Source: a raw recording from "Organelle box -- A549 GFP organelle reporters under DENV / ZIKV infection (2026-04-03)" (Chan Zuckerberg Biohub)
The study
Live A549 human lung adenocarcinoma cells, each well carrying one GFP-tagged organelle marker, were imaged in 3D every 6 hours on a spinning-disk confocal in two uninfected wells, one Dengue-virus well and one Zika-virus well.

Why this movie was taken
It is one of 18 uninfected control fields for LAMP1 (wells A1 and B1), a baseline for the 8 Dengue and 9 Zika fields; nobody chose it for what it shows. This field is from well A1; no virus was added. Left panel: GFP-tagged LAMP1, a lysosome marker, as a maximum projection that may not span the cells' whole depth, reduced in size and shown with gamma 0.7; the brightest parts can saturate. Right panel: label-free phase of the same field, one plane, reconstructed from brightfield. The machine-predicted nucleus and membrane channels are not shown. Four frames at 0, 6, 12 and 18 h after the first; 0.352 µm per pixel. Cells can move, divide or detach unseen between frames. Contrast is fixed across the set; bleaching, drift and focus are not corrected. Fields of one well may overlap and are not independent replicates.

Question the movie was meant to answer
Without virus, do the LAMP1 signal and the cells' number, shape and position change over 18 h, and if so how?

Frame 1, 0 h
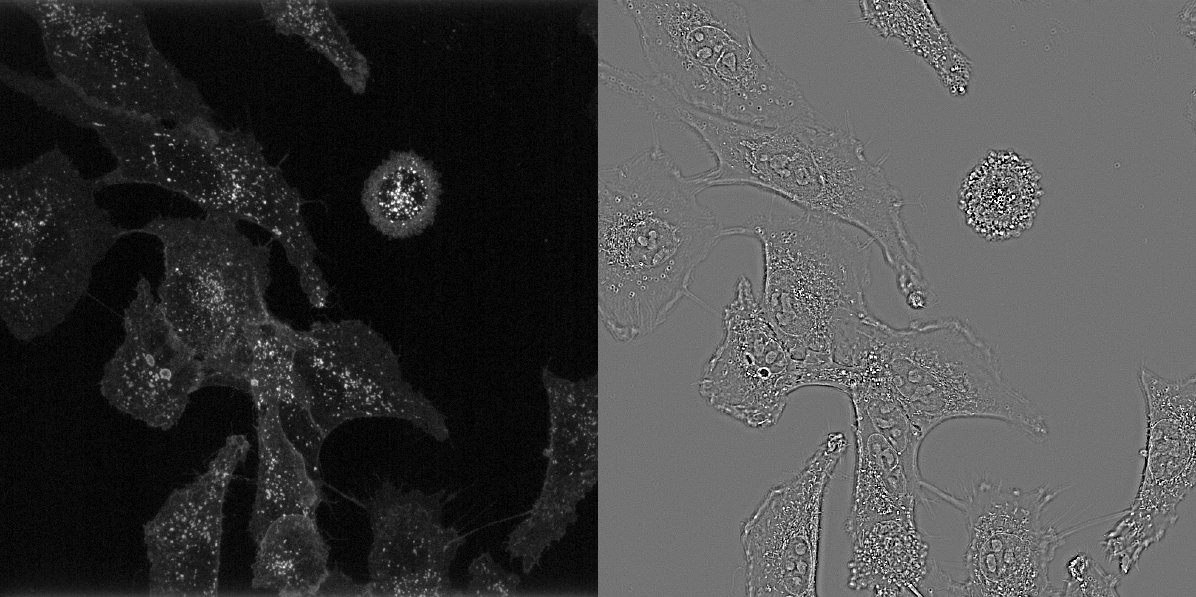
These A549 lung adenocarcinoma cells carry GFP-tagged LAMP1, a heavily glycosylated protein of the limiting membrane of late endosomes and lysosomes. These acidic organelles break down endocytosed and autophagic cargo, and in other cells motors move them both ways along microtubules between the perinuclear region and the periphery (PMC9452499). Some LAMP1 normally passes through the plasma membrane. With no virus added, the series asks how much lysosomes and cells change by themselves over 18 h, the baseline for judging Dengue and Zika wells.

At the start the culture is subconfluent: about 17 cells lie wholly or partly in the field and cover roughly half the substrate. Most are spread and adherent; several overlap or touch in a central cluster, while tapered ends and thin fibres reaching over bare substrate suggest a motile population. Each cell holds many separate LAMP1 puncta, often densest near the nucleus but also reaching into the processes, and a fainter signal outlines cell edges, consistent with a surface pool. One cell at the cluster's edge has two conspicuous LAMP1-rimmed vacuoles, the larger about 3 µm across, each enclosing a refractile body in phase; they are probably swollen endolysosomes with undigested content, so such enlargement occurs without infection. An isolated cell is a rounded disc about 30 µm across, its bright puncta crowded inside a hazy rim; it could be entering mitosis, poorly attached or dying, and no chromosome arrangement settles which.

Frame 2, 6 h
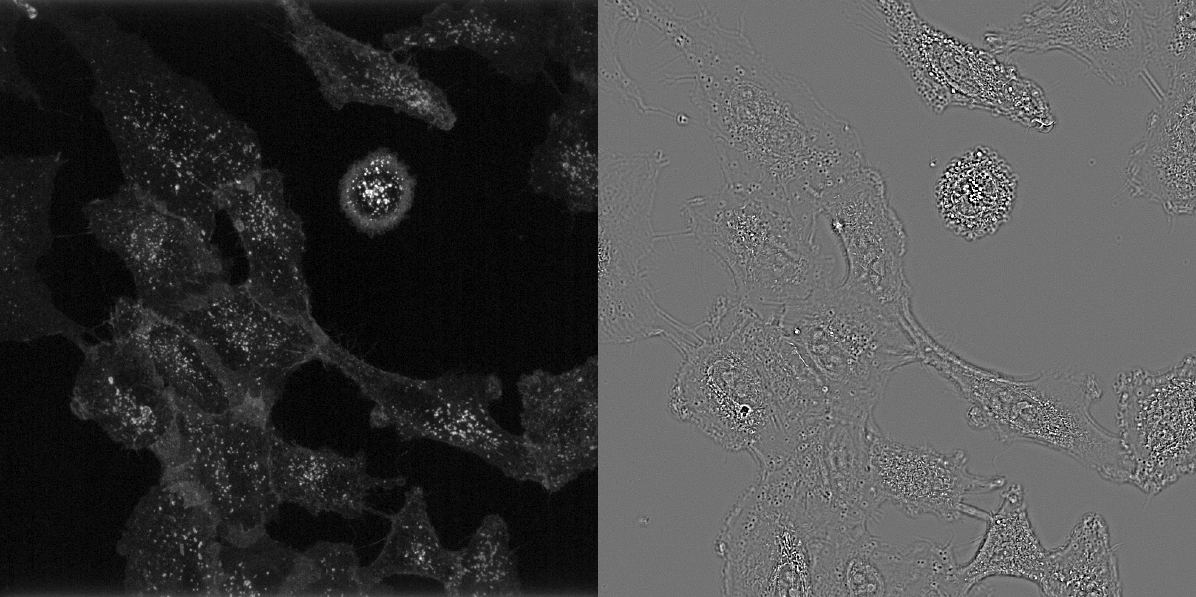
The cells have migrated and rearranged, while their lysosomes remain discrete LAMP1 puncta, denser around nuclei. The cluster is more crowded, and one elongated cell at its edge joins it through a narrow stalk, probably a trailing process still adhering as the body moves away. The tapered cell has advanced its tip by roughly 40 µm over the substrate, about 7 µm per hour on average. The field itself shifted about 9 µm between these times, as specks on the bare substrate show, and that shift is allowed for here. About 21 cells are in view, up from 17, and they cover nearly two thirds of the substrate; new cells at the borders show that some entered. Divisions may have contributed, but none was caught.

The vacuolated cell, still recognizable at the cluster's margin by a refractile body, keeps one LAMP1-rimmed vacuole, now set among crowded bright puncta; the second is no longer a clear ring and may have shrunk to a compact bright spot. A different cell in the cluster now shows a similar LAMP1-rimmed refractile body, so such organelles are not peculiar to one cell.

The isolated cell is still round and has hardly moved over the substrate, with its puncta rearranged and some looking larger. Persistence over 6 h, if continuous, makes ordinary mitosis, usually about an hour, less likely; poor spreading or stress fits better, and its intact outline shows no clear death.

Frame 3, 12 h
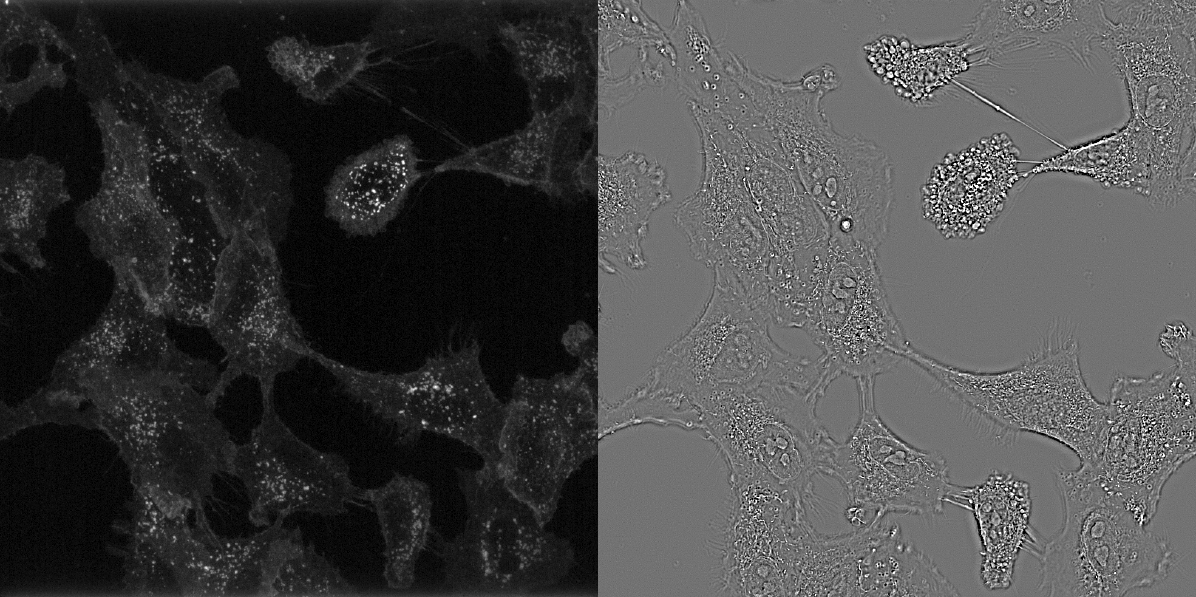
The uninfected cells keep rearranging, and some contract while others stay spread, and LAMP1 remains in discrete puncta without aggregation. The lysosomal signal does change in strength: the brighter puncta stand out about a third less above their surroundings than at 0 h, while the diffuse LAMP1 signal between them is unchanged. A uniform loss of GFP signal should have lowered both; thinner, more spread cells, less tagged LAMP1 per lysosome, or bleaching masked at the surface by fresh protein all remain possible. In the cluster, overlapping cells have elongated alongside one another, and one extends a broad, thin margin almost free of puncta, consistent with a lamella that lysosomes have not entered. A LAMP1-rimmed refractile body lies within the cluster, probably the one that appeared there at 6 h; the cell that was vacuolated at 0 h can no longer be identified confidently.

Near the top, a compact, knobbly cell trails straight fibres over bare substrate, probably the earlier tapered cell after retracting; one taut fibre runs to a neighbour. Another near the bottom is similarly compact, with fibres at both ends. Retraction during migration, rounding before division and stress all remain possible.

The formerly round cell is now oval, about 41 by 27 µm, its footprint up by roughly a quarter since 6 h, and its bright puncta have spread from the centre into a looser ring. Thin fibres join it to a neighbour's tapered tip. This suggests partial spreading and argues against simple death, though its rough surface may still signal stress.

The stalk has lasted 6 h with little displacement of its cell body, weakening my trailing-process reading; it may be a stable connection.

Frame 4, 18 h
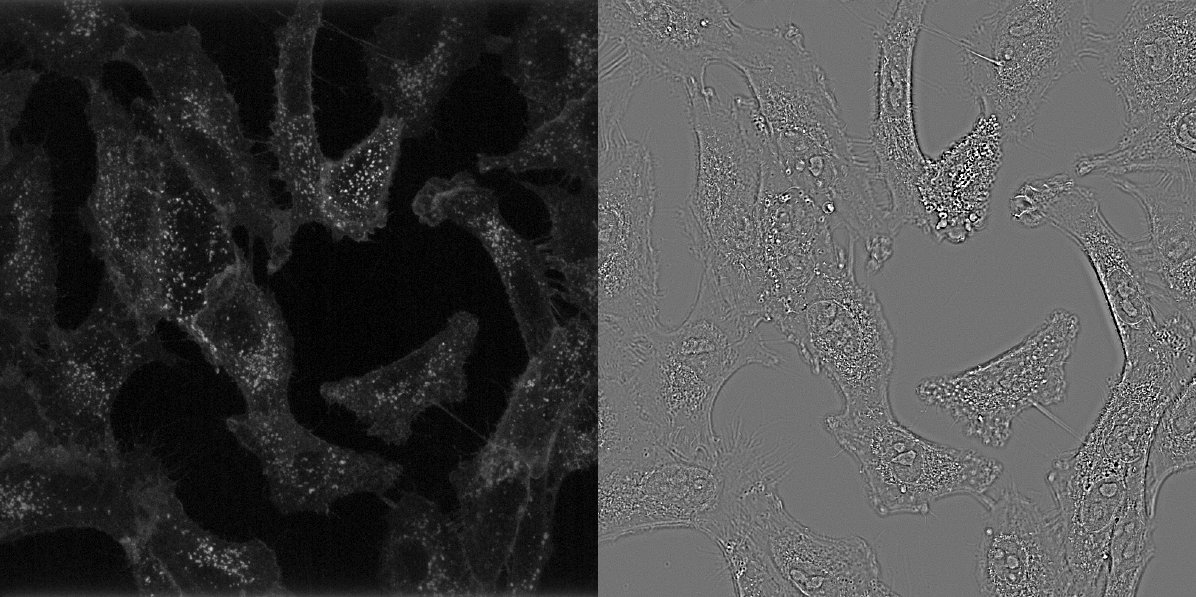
The uninfected cells keep remodelling their contacts and shapes, while their lysosomes stay discrete and mostly juxtanuclear. The stalked cell appears to have let go: a triangular cell now sits near its former place, free of the cluster and of the broad contact it had on its other side, where one thin fibre still tethers it. The connection I called possibly stable was therefore temporary. Within the cluster, a large flat cell has withdrawn, opening bare substrate, whereas the neighbour once joined by a thin bridge now meets the central cell along a broad contact. Migration and changing adhesion probably drive both.

The formerly round cell is now wedge-shaped and about 47 µm long, a third larger in footprint than at 0 h, with puncta dispersed through its body. This supports recovery of spreading, though it remains rough and granular. The compact top cell may have become the long strap-like cell beside it, but that identity is uncertain.

One cluster cell, as at 12 h, combines bright puncta with very faint diffuse LAMP1, suggesting that marker distribution differs between cells. Across the field the puncta stay at about their 12 h brightness, still roughly a third below the start, with the diffuse signal steady. Without virus, then, cell shape and position change strongly and the lysosomal puncta dim modestly. About 24–26 cells now cover nearly three quarters of the substrate, but cells cross the borders and no division was caught, so proliferation stays unproven.

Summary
LAMP1 marks the membranes of late endosomes and lysosomes, which in other cells are moved both ways along microtubules (PMC9452499); the fainter edge signal probably reports a surface pool. These uninfected A549 cells kept many separate LAMP1 puncta throughout, usually densest near the nucleus, while the cells changed around them. At 0 h about 17 cells formed a loose cluster with neighbours on open substrate. By 6 h the cluster had crowded, a tapered cell had advanced its tip about 40 µm and others had entered. At 12 h some cells were compact with taut fibres, probably from retraction, while another extended a lamella nearly free of puncta. By 18 h the stalked cell of 6–12 h had apparently detached, and cluster contacts had opened or broadened. One cell, round at 0 and 6 h, was oval at 12 h and wedge-shaped at 18 h, its puncta dispersing as it spread. Migration and changing adhesion probably drove most of this.

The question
Largely answered for this field. Shape and position clearly change without virus, as every pair of successive frames shows. LAMP1 remains punctate in all four frames without aggregation, but the brighter puncta lose about a third of their contrast, mostly by 12 h, while diffuse LAMP1 stays level; total signal per cell area falls by about 14%. Two control fields from the other uninfected well show the same dimming, by nearly half, but another field of this well hardly shows it, so it is common but not uniform. Puncta width changes little, so defocus explains little of it; bleaching, thinner cells in projection and less LAMP1 per lysosome are not separated. Cells in view rise from about 17 to 21, 22 and 24–26, though overlap makes counts approximate, and covered area rises from about 52% to 73%. Entry across borders contributes, helped by a roughly 9 µm shift of the field between 0 and 6 h; division may contribute, though none was caught. One field cannot set the baseline for infected wells: a fall in puncta brightness there need not be viral.

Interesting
1. The round cell respreads over 12–18 h, its footprint growing from about 700 to 930 µm², while its crowded puncta disperse. Spreading may give lysosomes room and microtubule tracks, or they may only look crowded because a rounded cell is thicker in projection. Identity is likely, mechanism uncertain. Imaging every few minutes with a microtubule label and 3D measurement would test this, and a viability dye would assess stress.

2. A cluster cell at 12 and 18 h has bright puncta but very faint diffuse LAMP1. It may keep less LAMP1 at its surface, or express less tagged protein. The contrast is fairly clear, but overlapping neighbours brighten the surroundings. Surface LAMP1 antibody staining of unpermeabilised cells, compared with total GFP per cell, would separate these.

3. LAMP1-rimmed vacuoles enclosing refractile bodies occur without virus. Of two in one cell at 0 h, one is still rimmed at 6 h among crowded puncta; a similar body appears in another cell at 6 h and is probably the one seen in the cluster at 12 and 18 h. They may hold poorly digestible cargo and last for hours, but identity across frames is only likely. Fast imaging with loaded dextran and an acidity probe would help, as would counting vacuolated cells across control fields.

